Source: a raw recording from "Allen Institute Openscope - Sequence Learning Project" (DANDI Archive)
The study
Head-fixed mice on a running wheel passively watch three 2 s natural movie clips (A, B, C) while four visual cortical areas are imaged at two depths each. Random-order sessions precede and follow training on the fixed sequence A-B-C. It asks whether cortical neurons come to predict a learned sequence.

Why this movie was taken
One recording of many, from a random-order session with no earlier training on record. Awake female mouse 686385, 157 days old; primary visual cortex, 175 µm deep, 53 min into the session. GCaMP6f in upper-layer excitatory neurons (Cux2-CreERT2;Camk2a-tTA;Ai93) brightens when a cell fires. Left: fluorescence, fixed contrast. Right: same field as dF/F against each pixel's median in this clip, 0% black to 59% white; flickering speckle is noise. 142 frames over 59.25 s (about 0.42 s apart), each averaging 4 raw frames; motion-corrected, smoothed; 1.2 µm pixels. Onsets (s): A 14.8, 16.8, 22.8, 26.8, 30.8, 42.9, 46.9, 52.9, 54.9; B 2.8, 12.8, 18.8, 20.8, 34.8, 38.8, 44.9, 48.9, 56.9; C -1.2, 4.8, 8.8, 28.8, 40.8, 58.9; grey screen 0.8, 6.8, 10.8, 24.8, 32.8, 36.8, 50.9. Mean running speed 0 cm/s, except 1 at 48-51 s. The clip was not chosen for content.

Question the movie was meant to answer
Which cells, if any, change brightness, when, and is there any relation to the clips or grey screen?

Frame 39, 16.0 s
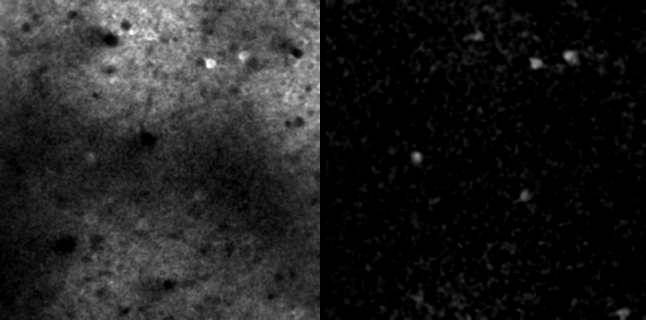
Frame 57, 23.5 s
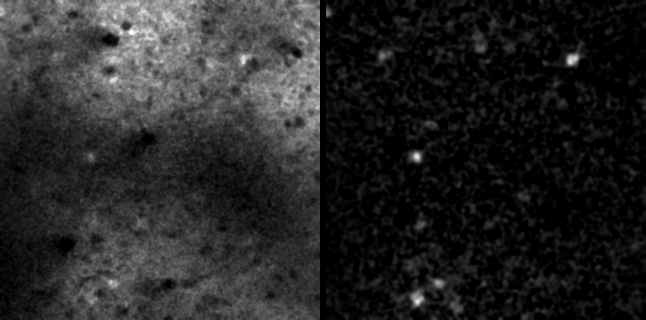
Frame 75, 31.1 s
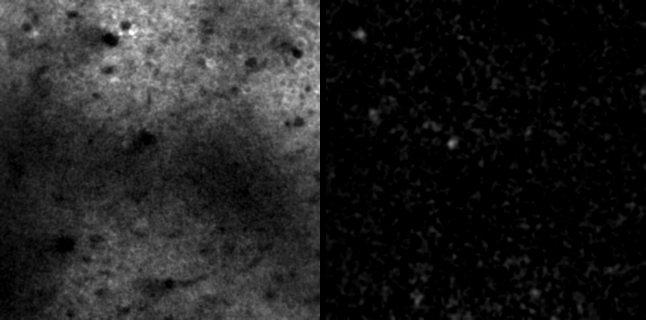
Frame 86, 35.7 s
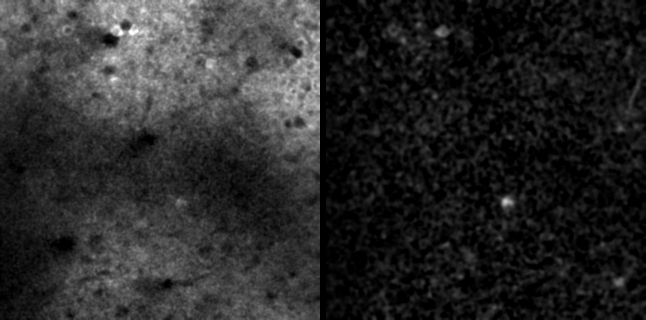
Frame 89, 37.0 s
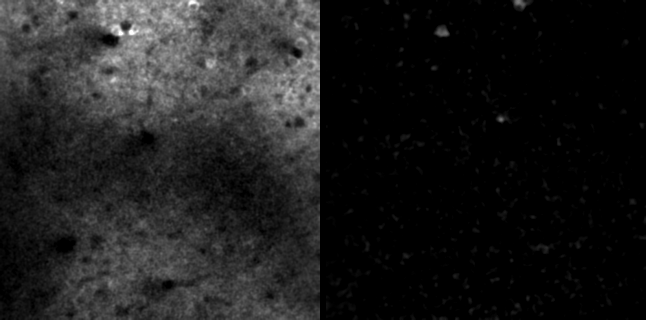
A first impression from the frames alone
The soma said to serve both A and late B may be two adjacent neurons with different preferred moments. Seen, judged by eye: the active spot has two repeatable positions a few micrometres apart. It sits slightly up and left at 16.0 and 16.8 s (1.2-2.0 s into A), 28.6 s (1.8 s into A) and 40.3 s (1.5 s into B). It sits slightly down and right at 23.5, 43.7, 47.5 and 55.5 s (0.6-0.8 s into A). Similar branching processes light below it at 43.7 and 47.5 s, but not in the first group. The other upper-right soma nearby keeps its place from 10.1 to 59.2 s, so drift is a poor explanation. Inference: one cell may prefer early A, and a touching neighbour may prefer late A and late B. That would revise the notes' main example of a neuron shared between clips, and would place neighbours with offset timing side by side.

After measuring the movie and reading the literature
One flickering spot is two overlapping brain cells
A spot in one mouse's visual cortex that looked like a single nerve cell is very probably two overlapping cells, one firing early in film clip A and the other late in clips A and B, and both were found again with similar timing a week later.

Whether both sources are cell bodies could not be tested directly: there is no z-stack or nuclear label. With that limit, two neurons rather than one very probably produce the flashes at the upper-right spot.

The spot has two positions 5.1 µm apart. Of 22 active frames, 11 show only the upper-left source, X, 6 only the lower-right source, Y, and 5 are mixed. X is round and soma-sized. Y is wedge-shaped, with fine processes. The part belonging only to X stays near baseline in 6 of 7 Y frames, and Y's foot does so in 6 of 6 X frames. In held-out frames two components explain 91% of the signal against 74% for one, and a third adds nothing.

The sources prefer different moments. Y fired early in 8 of 9 showings of clip A and in no B, C or grey period. X fired late in 4 of 9 A and 4 of 9 B showings and never in C or grey.

An independent movie of the same tissue seven days later repeats this. Footprints fitted afresh match at 0.96 and 0.93. X fired late in 6 of 10 A and 7 of 10 B, and Y early in 7 of 10 A. But Y also fired early in 5 of 10 B, so its preference for A alone did not hold.

Several measurements went against the reading. Spread of position alone is only just beyond that of other spots. A shifted copy of X resembles Y quite well, though less than Y resembles itself. Still tissue near the spot looks different in X and Y frames, as a movement in depth might cause. That difference is strongest close by, fades with distance, and is absent in early-A frames without an event, which suits Y's own dendrites better. Sideways drift is excluded: frames move at most 0.15 pixel. Averaging and smoothing could blend two cells but not create two footprints.

One correction: the example of a neuron shared between clips survives, because X serves late A and late B. What falls is the idea that the same cell also serves early A.

Y's early-B firing after training is only a lead; against earlier B trials that followed A it is not significant.

Mixing of overlapping cells is a known hazard (PMC8815790), and brief responses stable over weeks are known in V1 (PMC8397750). Only this pair and its timing are new. Why the two differ in timing is untested. I found no paper on the dataset. It is a secure correction in one pair in one mouse.

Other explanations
1. Sideways motion or drift of one cell (about 1%). Shifts ≤0.15 px; neighbours' centroids spread 0.41-0.98 px. A shifted X resembles Y (r=0.92, 0.95) but less than Y resembles itself (0.97, 0.98).

2. Stimulus-locked movement in depth sectioning one cell differently (about 2%). For: the texture difference. Against: match to the median image is no worse in X or Y frames than in quiet ones (p 0.11-0.63); early-A frames without an event (n=4 and 5) do not have the Y texture; the difference fades with distance and does not follow the static texture or its Laplacian (|r| ≤0.15); frame 43 shows both together.

3. One source is a dendrite or process, possibly of a third cell (about 4%). Against: both bodies are soma-sized, and Y is two-lobed with radiating processes.

4. Display, saturation or averaging (<1%). See the tests: positions come from the fluorescence panel, and weak and strong events share positions. Only frame 40 saturates the right panel at X.

5. Slow indicator decay. Explains tail frames such as 41, not the two footprints.

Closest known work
Nearest: PMC8815790 (opened in passages). Neighbouring cells and dendrites put false transients into one trace, recognised by a spatial profile that does not match the cell; NMF unmixing is the remedy. Same: mechanism and remedy. Different: not this dataset or movie timing.

PMC8397750 (opened in passages). V1 excitatory neurons answer a repeated movie in brief episodes (median about 0.66 s), stable in time and variable in gain over weeks; a neuron usually has several. Same: X and Y behave so. Different: the passages concern populations.

PMC4974656 (opened in passages). Local diversity of tuning with weak clustering in mouse V1. Different: gratings.

PMC10849505 (search result, not opened). Multi-day sequence learning in V1; relevant only to the side lead.

Left as new: only this particular pair, its timing, and the correction to the notes on this movie.

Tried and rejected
- Could the preparation of the movie have produced it? Averaging 4 raw frames (0.42 s) can mix X and Y in one frame (as perhaps in frame 43) and blurs peak times, but cannot create two fixed footprints; shrinking and smoothing blur them together. Collapsing depth within the optical section is why two cells share one spot. The excerpt is 59 s of a session, so trial counts are small; the day-7 excerpt is independent. The authors' motion correction cannot correct depth.
- Whole-frame and local drift: ≤0.15 px.
- Movement in depth: tested three ways, against overall, not fully excluded.
- Screen for a strong second component in six movies: one spot each passed 2 in the main and day-7 movies (the same site within a few pixels), one beside the very bright cell of rec_16015094 and two in rec_16014738, not examined further.
- In a check one day-7 control window was displaced and gave 1.61 px; correctly placed, the same cell gave 0.33. The pair itself had too few events there, so day-7 positions come from a check.

